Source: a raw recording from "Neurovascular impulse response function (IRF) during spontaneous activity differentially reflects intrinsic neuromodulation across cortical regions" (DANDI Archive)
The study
The authors image the dorsal cortex of awake, head-fixed mice through a wide-field microscope, with pupil, whisking and body movement, to ask whether the coupling between neuronal activity and blood vessels depends on neuromodulation and arousal, and how it differs across cortical regions.

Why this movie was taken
It is one of many resting-state recordings, with no stimulus; the excerpt was not chosen for any event and may be uneventful. Female Thy1-jRGECO1a mouse with a GRAB-ACh sensor. One of two imaged hemispheres, front up, midline at left. Panels, left to right, same field: neuronal calcium (jRGECO1a dF/F, -4.4 to +4.9%); acetylcholine (-3.9 to +3.1%); total hemoglobin change (blood volume, -1.8 to +2.9 uM); deoxyhemoglobin change (-3.7 to +3.1 uM). Brighter means more. Frames 0.2 s apart (two averaged), 0 to 37.2 s; smoothed; black is outside the brain mask. Single cells are not resolved; scale not recorded. Vessel outlines or dimming in panels 1-2 can be artefacts. Pupil (run median 0.24) is smallest, 0.13, at about 20 s and largest, 0.31, at the end; whisking stays low (at most 0.18 of 1.00, near 23 s).

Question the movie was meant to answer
How do calcium, acetylcholine and hemoglobin vary over space and time during spontaneous activity, and how, if at all, are they related to one another and to pupil size?

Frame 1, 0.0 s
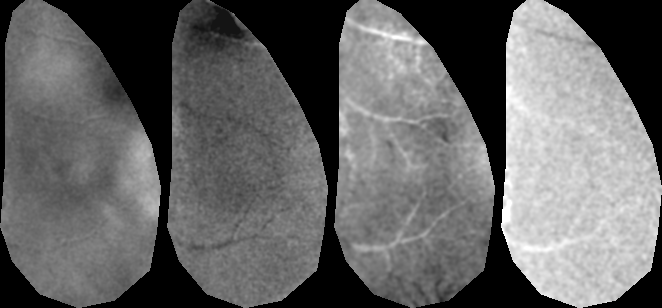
The dorsal cortex of this awake mouse is at rest, with neurons, cholinergic input and blood supply all fluctuating without a stimulus. jRGECO1a reports calcium from the summed spiking and dendritic activity of Thy1-expressing, mainly excitatory neurons. GRAB-ACh reports acetylcholine released largely by basal forebrain axons, whose activity in other work rises with arousal. Active neurons, with interneurons and astrocytes, normally make arterioles dilate within about a second or two. The extra inflow raises total hemoglobin and, because it outruns oxygen use, washes out deoxyhemoglobin. Acetylcholine could alter this coupling, by acting on neurons or on vessels, and the recording tests whether it does so equally across regions.

At the start, cortical activity is regional: calcium is higher in medial frontal, probably secondary motor, cortex and along the lateral edge, probably lateral sensory cortex, and low at the anterolateral margin. Acetylcholine is low everywhere, but in a gradient: about -3% at the frontal pole and -1% posteriorly, so cholinergic tone may be lowest frontally, although the very dark frontal corner may be artefact. Deoxyhemoglobin is high almost everywhere while tissue blood volume is moderate and somewhat higher frontally, so the blood is relatively poorly oxygenated, as expected when flow is low relative to oxygen use. The hemoglobin pattern does not mirror the calcium patches, but one frame cannot show a delayed response.

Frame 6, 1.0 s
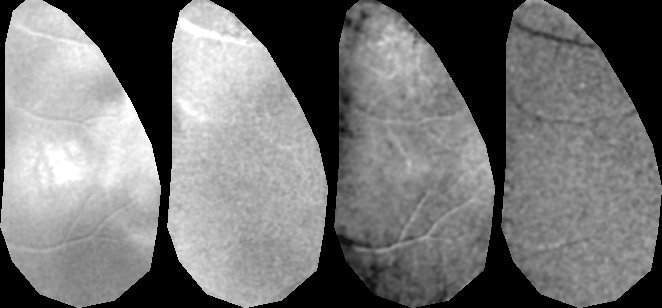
Cortical activity goes from patchy to widespread. Up to 0.8 s calcium mainly waxes and wanes laterally, probably in sensory cortex, growing into a broader patch. By 1.0 s it is raised over most of the hemisphere, with a new focus in medial central cortex, possibly limb or trunk sensorimotor areas. Such a focus could accompany a small body movement, but none is documented here.

Acetylcholine, low and still falling frontally at 0.8 s, also jumps almost everywhere by 1.0 s, most in medial frontal cortex. Cholinergic axons could drive this, but at the same step blood volume drops along the midline and in the medial ends of the veins draining toward it. A brief emptying of the midline sinus, for example with a breath or small movement, would fit; vessels rarely change that fast, so brain motion or imperfect blood correction may also contribute.

Deoxyhemoglobin falls steadily beforehand, by about 1.5 uM, while blood volume rises only modestly. This improving oxygenation precedes the calcium surge, so it more likely reflects earlier activity or a slow vascular oscillation than a response to it.

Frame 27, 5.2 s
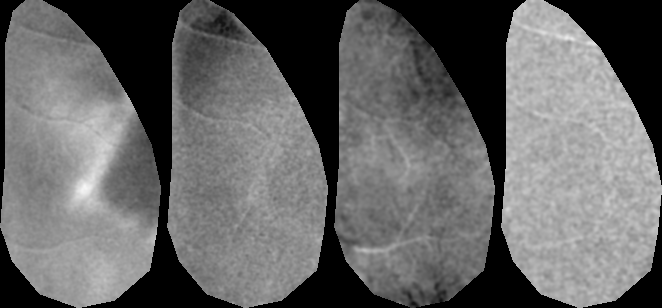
The medial central cortex now shows what looks like a local vascular response to its own activity. The calcium focus there fades after 1.0 s, revives briefly at 2.0 s and is gone by 2.2 s, while blood volume in nearly the same place climbs to a peak at 2.0-2.2 s and outlasts the firing, fading only by 5.2 s. The delay of about a second fits arteriole dilation, but deoxyhemoglobin shows no extra local washout, only a hemisphere-wide minimum near 2.0 s and a return to high by 5.2 s.

Lateral cortex, probably including whisker somatosensory areas, fires two bursts, at 3.0 s and at 4.6-4.8 s. After the second, raised calcium steps inward from the lateral edge at 5.0 s into a sharp band along the area's medial border by 5.2 s, leaving the edge quiet. A wave moving medially with suppression behind it would fit, as would neighbouring areas switching in turn. Blood volume does not yet follow this band.

Acetylcholine falls overall, most frontally, broken by jumps at 2.0 and 3.2 s. Only the second comes with midline blood-volume loss, and its frontal excess outlasts that loss by about 0.4 s, so artefact does not account for everything.

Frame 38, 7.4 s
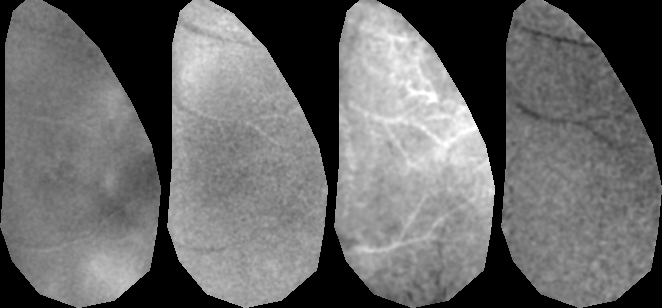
Lateral sensory cortex fires another burst, its strongest so far. The medial-border band fades by 6.0 s and calcium surges at the lateral edge at 6.4 s. By 6.6 s the raised calcium reaches farther forward and medial, and by 7.0 s the burst site is below its surroundings. By 7.4 s most of the hemisphere is quiet apart from a posterior focus, probably visual cortex.

Blood volume now appears to follow the earlier band: a strip near its position fills from about 6.4 to 7.0 s, 1-2 s later, as expected for arteriole dilation. By 7.4 s blood volume is high across anterior and lateral cortex, including branching surface vessels. Deoxyhemoglobin, which peaked at 5.8 s, is low. That fits oxygenated inflow, extending well beyond the active patches.

Acetylcholine starts rising frontally at 6.8 s and jumps most there at 7.0 s, just as midline blood volume vanishes. The sensor's lead, and the frontal excess still present at 7.4 s when the midline has refilled, make cholinergic release more plausible, although motion or imperfect blood correction probably sharpens the step. Low deoxyhemoglobin also persists at 7.4 s, so the oxygenation is probably real.

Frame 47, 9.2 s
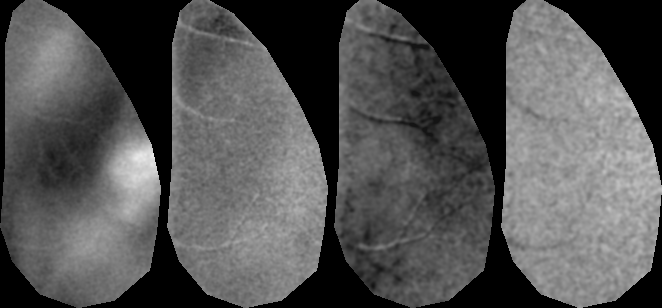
A hemisphere-wide inflow of oxygenated blood peaks and then reverses. Blood volume stays high until about 8.2 s, when deoxyhemoglobin reaches its minimum, deepest along two vessels, probably veins; it stays low to 8.6 s. A washout that trails the filling supports the earlier suggestion of real oxygenation. Blood volume then falls, first anterolaterally, and deoxyhemoglobin rises everywhere by 9.2 s, as if arterioles were re-narrowing and flow dropping. Paired bright and dark vessel edges suggest motion exaggerates the speed.

Neurons first fire broadly at 7.6 s, with small central foci, then become strongly regional. From 8.4 s a central to anterolateral zone goes quiet while small anterolateral and posterolateral foci emerge; by 9.2 s the first is gone and lateral sensory cortex, possibly whisker areas, fires strongly, with medial frontal cortex also active. Blood volume under this burst is still low, so any response to it has yet to come.

Frontal acetylcholine rises again with the 7.6 s firing, then falls through 8.4 s while deoxyhemoglobin is still low. Waning cholinergic release is plausible here, and it precedes the vascular reversal.

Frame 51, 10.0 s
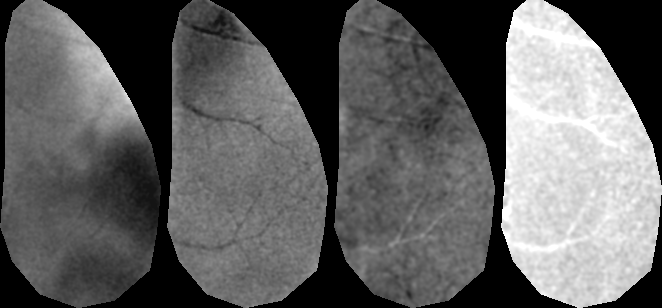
The lateral sensory burst ends within about half a second, and activity reappears in other areas. Calcium at the burst site drops below baseline by 9.4 s, a focus persists posteromedially at 9.6 s, and by 10.0 s lateral cortex is strongly suppressed. The anterolateral margin, probably orofacial sensorimotor cortex, goes from its lowest level at 9.6 s to strongly active at 10.0 s. This could be excitation followed by network inhibition, or separate areas alternating.

Blood oxygenation keeps falling: deoxyhemoglobin rises everywhere, steeply by 9.6 s, and most in the vessels that washed out earlier, supporting their identity as veins. Reduced flow with continuing oxygen use would explain this. Blood volume recovers modestly by 10.0 s, about twice as much over lateral cortex (roughly 1.1 uM) as on average across the hemisphere, starting within half a second of the 9.2 s burst. A small local dilation, partly hidden by the hemisphere-wide low, would fit.

Acetylcholine shows no surge and stays lowest frontally. A faint posterolateral rise at 9.6 s overlaps the calcium focus, so local release or signal crosstalk is possible; the dark vessels probably reflect incomplete hemoglobin correction.

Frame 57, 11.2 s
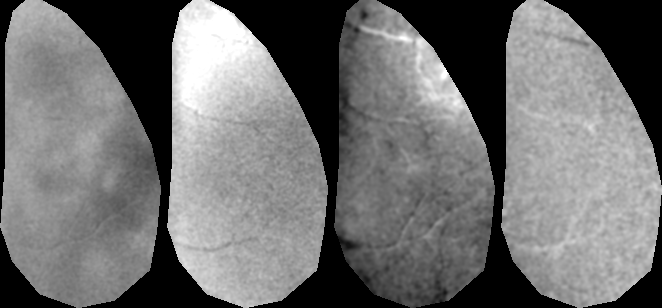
Anterolateral cortex, probably orofacial sensorimotor, now gives the clearest local neurovascular response so far. Its neurons stay strongly active from 10.2 to 11.0 s, then fall quiet by 11.2 s. Blood volume there starts rising by 10.4-10.6 s, is clear at 10.8 s and fills the tissue and a branching surface vessel by 11.2 s, as expected if local arterioles dilate within about a second of firing. Lateral sensory cortex fires again briefly at 10.4-10.6 s with only a faint rise over it, so coupling differs in size between areas or events, perhaps because this burst was weak and short.

Deoxyhemoglobin falls hemisphere-wide from 10.8 s, too diffusely to be washout from that patch alone.

Acetylcholine, faintly raised over the anterolateral focus (local release or signal crosstalk), starts up at 11.0 s and jumps at 11.2 s, most in frontal cortex. Cholinergic release is possible, but midline blood volume is again lost. Such jumps, at 1.0, 3.2, 7.0 and now 11.2 s, recur irregularly, as would brief arousals, breaths or small movements.

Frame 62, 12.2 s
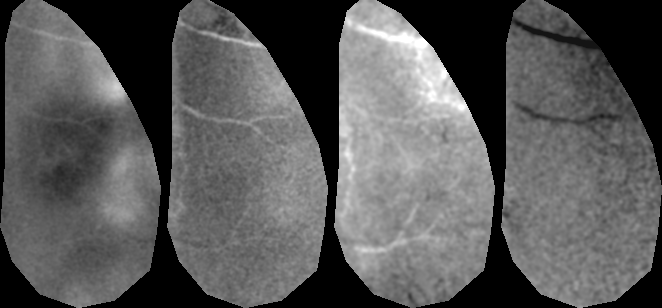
Anterolateral cortex completes a local neurovascular response, now with the washout that was missing. After its neurons' burst ended by 11.2 s, blood volume there keeps rising to a peak near 11.6-11.8 s, then recedes by 12.2 s. Deoxyhemoglobin falls first in this area, from about 11.4 s, and most deeply in the adjacent anterior vessel, probably its draining vein. Fresh arterial inflow outrunning oxygen use would explain this, so the patch now contributes a washout of its own. The fall later spreads backward to a second vein and most of the hemisphere, suggesting a broader flow increase as well.

Neurons, mostly quiet at 11.6 s apart from a brief anterolateral revival at 11.8 s, become regional again: by 12.2 s anterolateral and lateral sensory cortex fire while central-medial cortex is strongly suppressed. Anterolateral blood volume is already declining, so it reflects the previous burst.

Frontal acetylcholine decays over about 0.8 s, outlasting the midline recovery at 11.4 s, so some real release is possible. Its faint lateral rise overlaps calcium, and its newly bright veins probably reflect imperfect hemoglobin correction.

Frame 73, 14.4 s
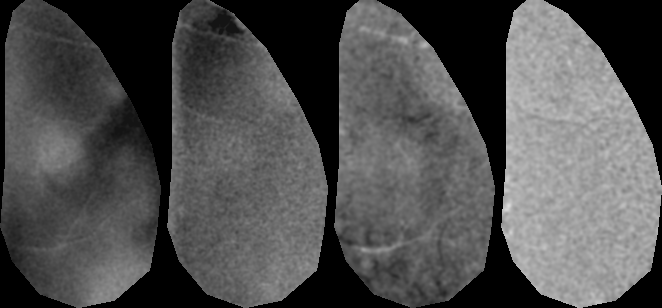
The cortex loses its oxygenated inflow while neuronal activity breaks back into short regional bursts. Deoxyhemoglobin climbs from its 12.6 s minimum, holds near mid-level until 13.8 s and is moderately and almost uniformly raised by 14.4 s, as the anterior vein loses its washout. Blood volume falls mainly after 13.2 s. Falling flow with continuing oxygen use would explain both.

Calcium is broadly raised medially at 12.6 s, and briefly in an anterolateral focus at 12.8 s and laterally at 13.4 s, before anterior-central cortex is suppressed by 13.6 s. A small medial central focus near the 1.0 s site stands out from 13.8 s. Anterolateral cortex fires intensely at 14.0 s; by 14.4 s its burst is over and an oblique quiet band lies just behind it. Inhibition after the burst or alternation of areas could fit. Blood volume shows no response to this burst yet, but only 0.4 s has passed.

Acetylcholine jumps at 12.6 s, again with midline blood-volume loss and only 1.4 s after the last, so artefact remains possible. Its later frontal fall, clearest from 14.0 s, could reflect waning cholinergic release, but it follows the start of the deoxygenation and so probably does not trigger it.

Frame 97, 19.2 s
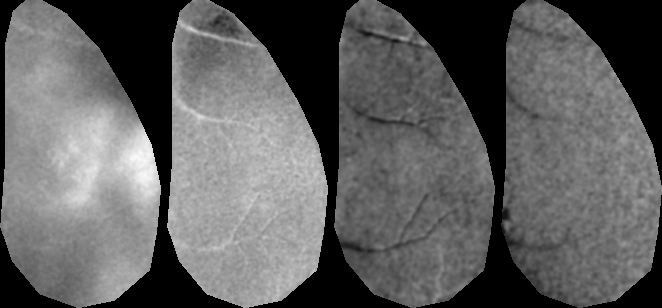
Frontal and anterolateral cortex give another strong neurovascular response. Calcium surges at 15.0 s in medial frontal cortex and at the lateral edge together; the lateral burst lasts about 0.2 s, then anterolateral neurons stay active at 15.4-16.0 s while the medial central site and, later, lateral sensory cortex fall quiet. Anterior blood volume starts rising by 15.6-16.0 s and by 16.8 s fills tissue and a branching surface vessel, probably an arteriole, about a second after the firing. Deoxyhemoglobin falls hemisphere-wide to a minimum at 18.0 s, so washout again trails filling.

By 16.8 s firing has moved to an oblique central-lateral band and a posterior focus; no distinct blood-volume strip follows. After a lull, the lateral edge fires strongly at 18.8 s and activity extends into central cortex by 19.2 s, too recently to judge the vascular response.

Acetylcholine jumps at 16.6 s, most frontally, with midline blood-volume loss. At 18.0 s, however, the midline and veins lose volume just as sharply without a frontal sensor jump, so venous loss alone does not produce one, and some release at 16.6 s is plausible. A weaker rise at 19.2 s comes near the pupil minimum, which argues against a large arousal surge.

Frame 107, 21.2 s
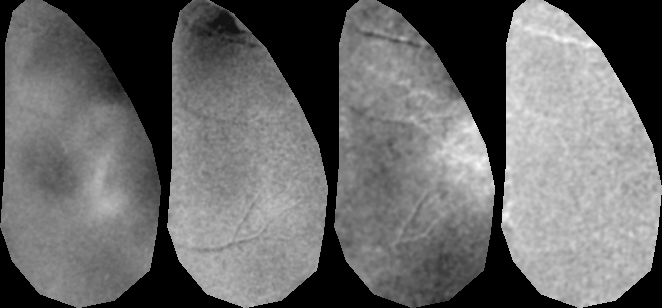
Lateral sensory cortex, probably including whisker areas, fires its strongest burst so far, and its blood supply now clearly responds. After a lull at 19.6 s, calcium lights a curved lateral patch at 20.0 s, surges at the lateral edge at 20.2-20.4 s and spreads forward and medially by 20.6 s. By 20.8 s it peaks in a medial band while the edge declines. At 21.0 s the strongest activity lies farther back, in posterior central-lateral cortex, and only a streak remains at 21.2 s. A wave travelling medially, as suggested at 5.2 s, fits the first half; the backward turn means it then curves or a neighbouring area takes over.

Blood volume rises faintly at the lateral edge at 20.8 s and strongly by 21.2 s, about a second after the burst began, as expected for arteriole dilation. Weaker bursts may have been too small or brief to show as clearly. Posterior blood volume falls after local calcium is low, so less vasodilator drive is possible there. Deoxyhemoglobin is high everywhere, with no local washout yet.

Frontal acetylcholine stays low and the pupil is near its minimum, so an arousal surge probably did not drive this burst. The faint lateral acetylcholine rise overlaps calcium, so crosstalk remains possible.

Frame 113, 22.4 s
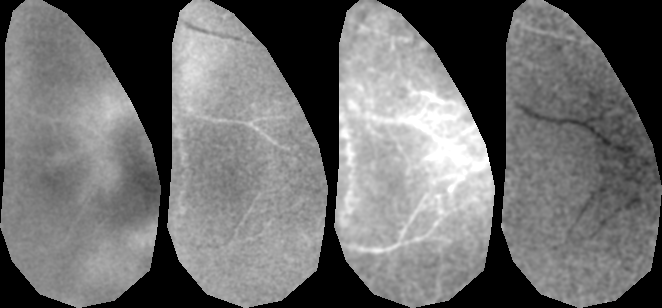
Lateral sensory cortex completes the neurovascular response to its 20.2-20.8 s burst. Its blood volume keeps rising through 22.4 s, while its neurons are mostly suppressed, so the supply reflects earlier firing. Filling spreads along branching surface vessels to the midline and, later, posterior cortex, suggesting dilation propagates upstream or a broader flow increase joins in. Deoxyhemoglobin begins falling at 21.6 s and by 22.4 s is lowest in lateral tissue and nearby vessels, probably draining veins: the local washout missing at 21.2 s.

Neurons fire briefly at the anterior lateral edge at 21.6 s, posteriorly at 22.0 s, and in a central-lateral band by 22.2-22.4 s. Another medially moving wave could explain the band, but not the posterior foci.

Acetylcholine jumps frontally at 21.8 s and stays raised, this time without midline blood-volume loss. Real release is therefore more plausible than before, perhaps preceding the slight whisking near 23 s, though sensor-bright vessels show blood contamination. It follows the onset of filling, so it could not have initiated it.

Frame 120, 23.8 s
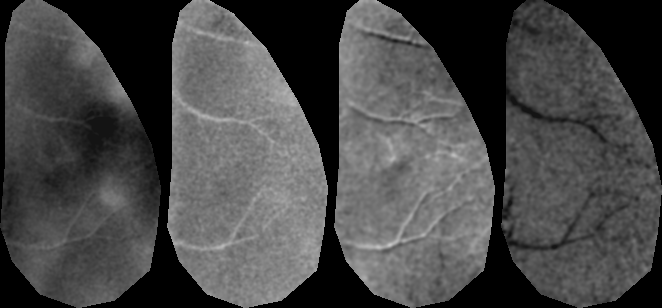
The lateral flow response ends while its oxygenation lingers. Blood volume stays high until 22.6 s, falls from 22.8 s and is largely gone by 23.6 s, as expected when vasodilator drive fades and arterioles re-narrow. Deoxyhemoglobin falls hemisphere-wide, deepest in the veins near 22.8-23.2 s, and recovers only slightly by 23.8 s. Washout thus again trails filling.

Neurons in the central-lateral band give way to raised calcium and small foci farther medially at 22.6 s, consistent with medial spread. Posterolateral cortex, probably higher visual or auditory areas, fires strongly at 22.6-22.8 s without a distinct blood-volume patch by 23.8 s. Most cortex then goes abruptly quiet, sparing a posterolateral focus and the anterolateral edge. This may be a network down-state, but paired vessel edges suggest motion exaggerates it.

Acetylcholine peaks again at 23.0 s, with brief midline blood-volume loss, then fades and loses its frontal emphasis by 23.8 s. This raised period, about two seconds long, comes as the pupil widens from its minimum and the slight whisking occurs, so a modest arousal with cholinergic release is plausible. The low-deoxyhemoglobin veins are sensor-bright, so blood contamination still adds to the signal.

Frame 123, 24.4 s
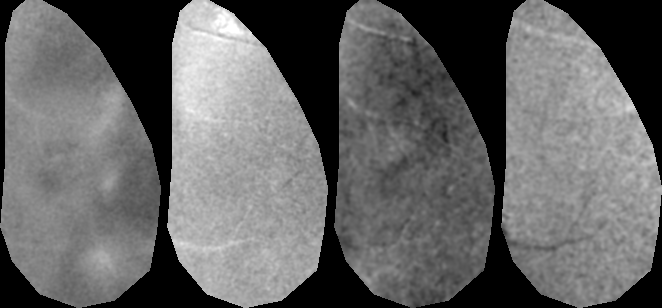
Central-lateral sensorimotor cortex passes through a deep, brief silence and then fires again. At 24.0 s its neurons reach very low calcium while frontal, posterior and lateral-edge cortex recover, so the quiet at 23.8 s narrows to a regional down-state. Its smooth outline ignores vessels, making motion alone a poor explanation. Calcium returns almost everywhere by 24.2 s, strongest at the lateral edge. By 24.4 s the edge is quiet and an oblique band is active just medial to it, consistent with another medially travelling wave. A separate posterior focus, probably visual cortex, also fires.

Blood volume falls, most anteriorly, and deoxyhemoglobin rises across the hemisphere by 24.4 s as the anterior vein loses its washout: the oxygenated inflow is ending. The step is faster than vessels usually change, so artefact probably exaggerates it.

Acetylcholine jumps at 24.2 s, again with midline blood-volume loss, but stays high frontally after the midline recovers. Release following the slight whisking is possible; the matching anterior blood-volume drop leaves imperfect correction possible too.

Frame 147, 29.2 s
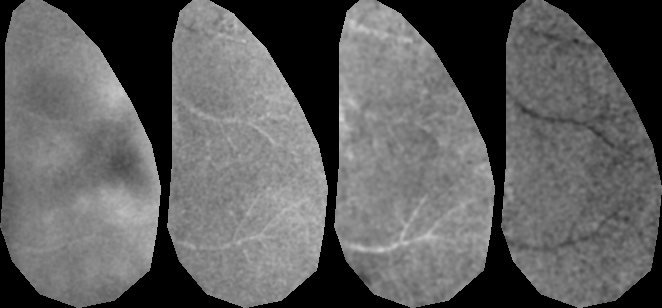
Cortical blood passes from low to high oxygenation while lateral sensory cortex goes from deep silence to a burst nearly as strong as that at 20.2-20.8 s. Its neurons reach very low calcium at 25.2-25.8 s. Calcium returns broadly at 26.0-26.2 s, sags again by 27.4 s, and then fires intensely in lateral cortex at 27.6 s, with separate posteromedial and medial frontal foci, while the anterolateral margin is suppressed. Activity becomes widespread at 27.8 s, lines the lateral and anterolateral edge by 28.4 s, and by 29.2 s flanks a quieter former burst site. Spread or alternation could fit.

Blood volume is lowest at 26.0 s, and deoxyhemoglobin peaks at 26.4-26.6 s, especially in veins, as expected when flow lags oxygen use. Lateral tissue fills by 28.2-28.4 s, ahead of anterolateral cortex, and most cortex by 28.8 s, when deoxyhemoglobin is low. Arteriole dilation after the burst fits this order, but deoxyhemoglobin was already below its peak by 27.6 s, so a broader vascular swing probably contributes.

Acetylcholine jumps with the broad calcium rises at 26.0-26.2 and 27.8 s and again at 28.6 s, with midline blood-volume loss each time. At 27.6 s its lateral and posterior patches match calcium unusually closely, suggesting local release or crosstalk rather than global arousal.

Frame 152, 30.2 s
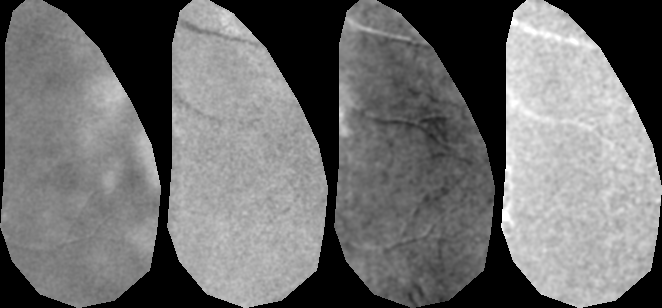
The cortex loses the oxygenated inflow that filled it by 29.2 s. Blood volume falls at 29.4 s across lateral and central cortex, sparing medial frontal cortex, and is deepest anterolaterally by 29.6 s, with branching anterior vessels especially low by 29.8 s. Veins lose their washout more gradually and turn deoxyhemoglobin-rich by 30.2 s, again trailing the volume change. Arteriolar re-narrowing with continuing oxygen use would explain this order, although the abrupt volume trough at 30.0 s and partial rebound at 30.2 s are probably exaggerated by artefact.

Anterolateral neurons fire most strongly at 29.6 s, just as their blood volume falls. No local filling appears by 30.2 s, unlike at 11.2 s, so a hemisphere-wide vascular swing may mask or override this response. Posterolateral activity shrinks to a small central-lateral focus by 30.0 s, and the lateral edge fires by 30.2 s.

Acetylcholine jumps at 30.0 s exactly with the blood-volume trough and midline loss, together with a modest broad calcium rise, and its vessel contrast then reverses. Imperfect blood correction probably contributes, but a similar trough at 18.0 s brought no sensor jump, so release is not excluded.

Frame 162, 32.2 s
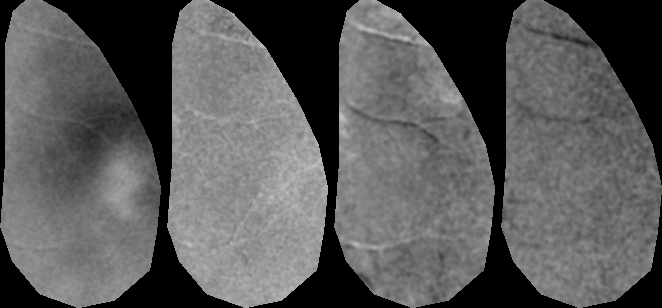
Cortex fires almost everywhere at 31.2-31.4 s, led by anterolateral neurons, and anterolateral cortex regains a visible neurovascular response. Anterolateral calcium, raised from 30.6 s, peaks at 31.2 s; by 31.4 s central and medial sites, including the 1.0 s focus, have joined, and all are quiet by 31.6 s. Anterolateral blood volume is clearly raised by 31.8 s and still modestly so at 32.2 s, a delay that fits arteriole dilation and supports a vascular swing having masked the 29.6 s response. Deoxyhemoglobin, however, falls hemisphere-wide from 30.6 s, before this filling, so a broader flow recovery probably contributes; the anterior vein is washed out by 32.2 s.

Lateral sensory neurons, suppressed during the peak, fire at the edge at 31.8-32.0 s. By 32.2 s their activity lies farther medially beside a deeply quiet central and anterolateral zone, fitting a medially moving wave with surrounding inhibition. No blood-volume patch follows yet.

Acetylcholine rises with the broad firing at 31.2-31.4 s, strongest frontally, as midline blood volume is lost. It stays high frontally at 31.6 s after the midline has recovered, then fades by 32.0-32.2 s while deoxyhemoglobin keeps falling. Release as part of a brief hemisphere-wide activation is plausible.

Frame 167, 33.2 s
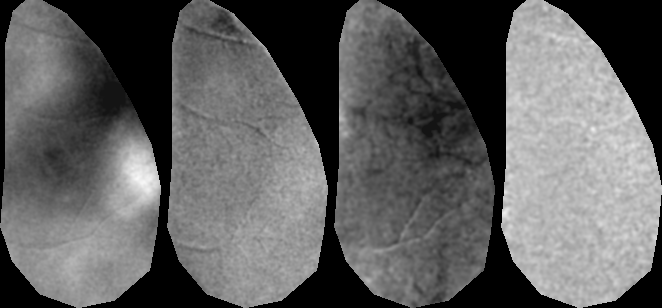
Anterolateral cortex loses its blood supply after its neurons have gone quiet. They were already suppressed by 32.0-32.2 s; blood volume there drops from 32.4 s and is deeply low by 33.0 s, with branching surface vessels, probably arterioles, standing out as depleted. Deoxyhemoglobin rises more gradually, the anterior vein losing its washout by 32.8 s and nearly the whole hemisphere being high by 33.2 s. Arteriolar re-narrowing about a second after the 31.2-31.4 s burst ended would fit, helped by a hemisphere-wide vascular swing. The neurons sink to their deepest silence at 32.8-33.2 s, after the volume fall has begun, so that deepening does not explain its start.

Lateral sensory cortex keeps firing for the whole second, weakens slightly at 32.6-32.8 s, then surges at the lateral edge by 33.2 s. Its focus shifts outward, so the medially moving wave proposed at 32.2 s does not continue. Lateral blood volume is still low, but the surge is too recent to judge its response.

Acetylcholine declines modestly, most frontally, without an abrupt jump. Its faint lateral rise overlaps calcium, and its vessels turn from bright to dark as deoxyhemoglobin rises, so crosstalk and blood contamination remain likely.

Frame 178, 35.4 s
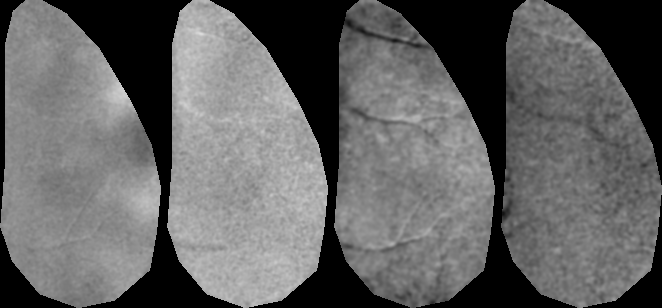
Lateral sensory cortex peaks at 33.4 s in one of its strongest bursts and gets a small local inflow of its own. Calcium there has fallen by 33.6 s, and lateral blood volume climbs about 1.2 uM between 33.4 and 34.2 s while anterolateral tissue stays low, a delay that fits local dilation riding on a hemisphere-wide low. Veins are richest in deoxyhemoglobin at 33.6-34.2 s, so flow elsewhere is still poor.

Frontal cortex probably then receives acetylcholine before oxygenated blood returns. The sensor jumps between 34.4 and 34.6 s, strongest in medial frontal cortex, dips at 34.8 s, pulses again at 35.0 s and is nearly even by 35.4 s. No midline blood-volume loss accompanies either pulse, so real release is more plausible than in most earlier jumps, and basal forebrain drive at the start of the later pupil dilation would fit. A one-step frontal hemoglobin rise and reversed posterior vessel contrast at 34.6 s still suggest some motion.

Calcium also rises broadly at 34.6 and 35.0 s, with a small medial central focus near the 1.0 s site, and has subsided by 35.4 s to anterolateral and lateral-edge foci. Blood volume recovers broadly as deoxyhemoglobin falls from 34.6 s and plunges by 35.4 s. Acetylcholine or widespread firing could promote this dilation, but a recurring vascular swing could too.

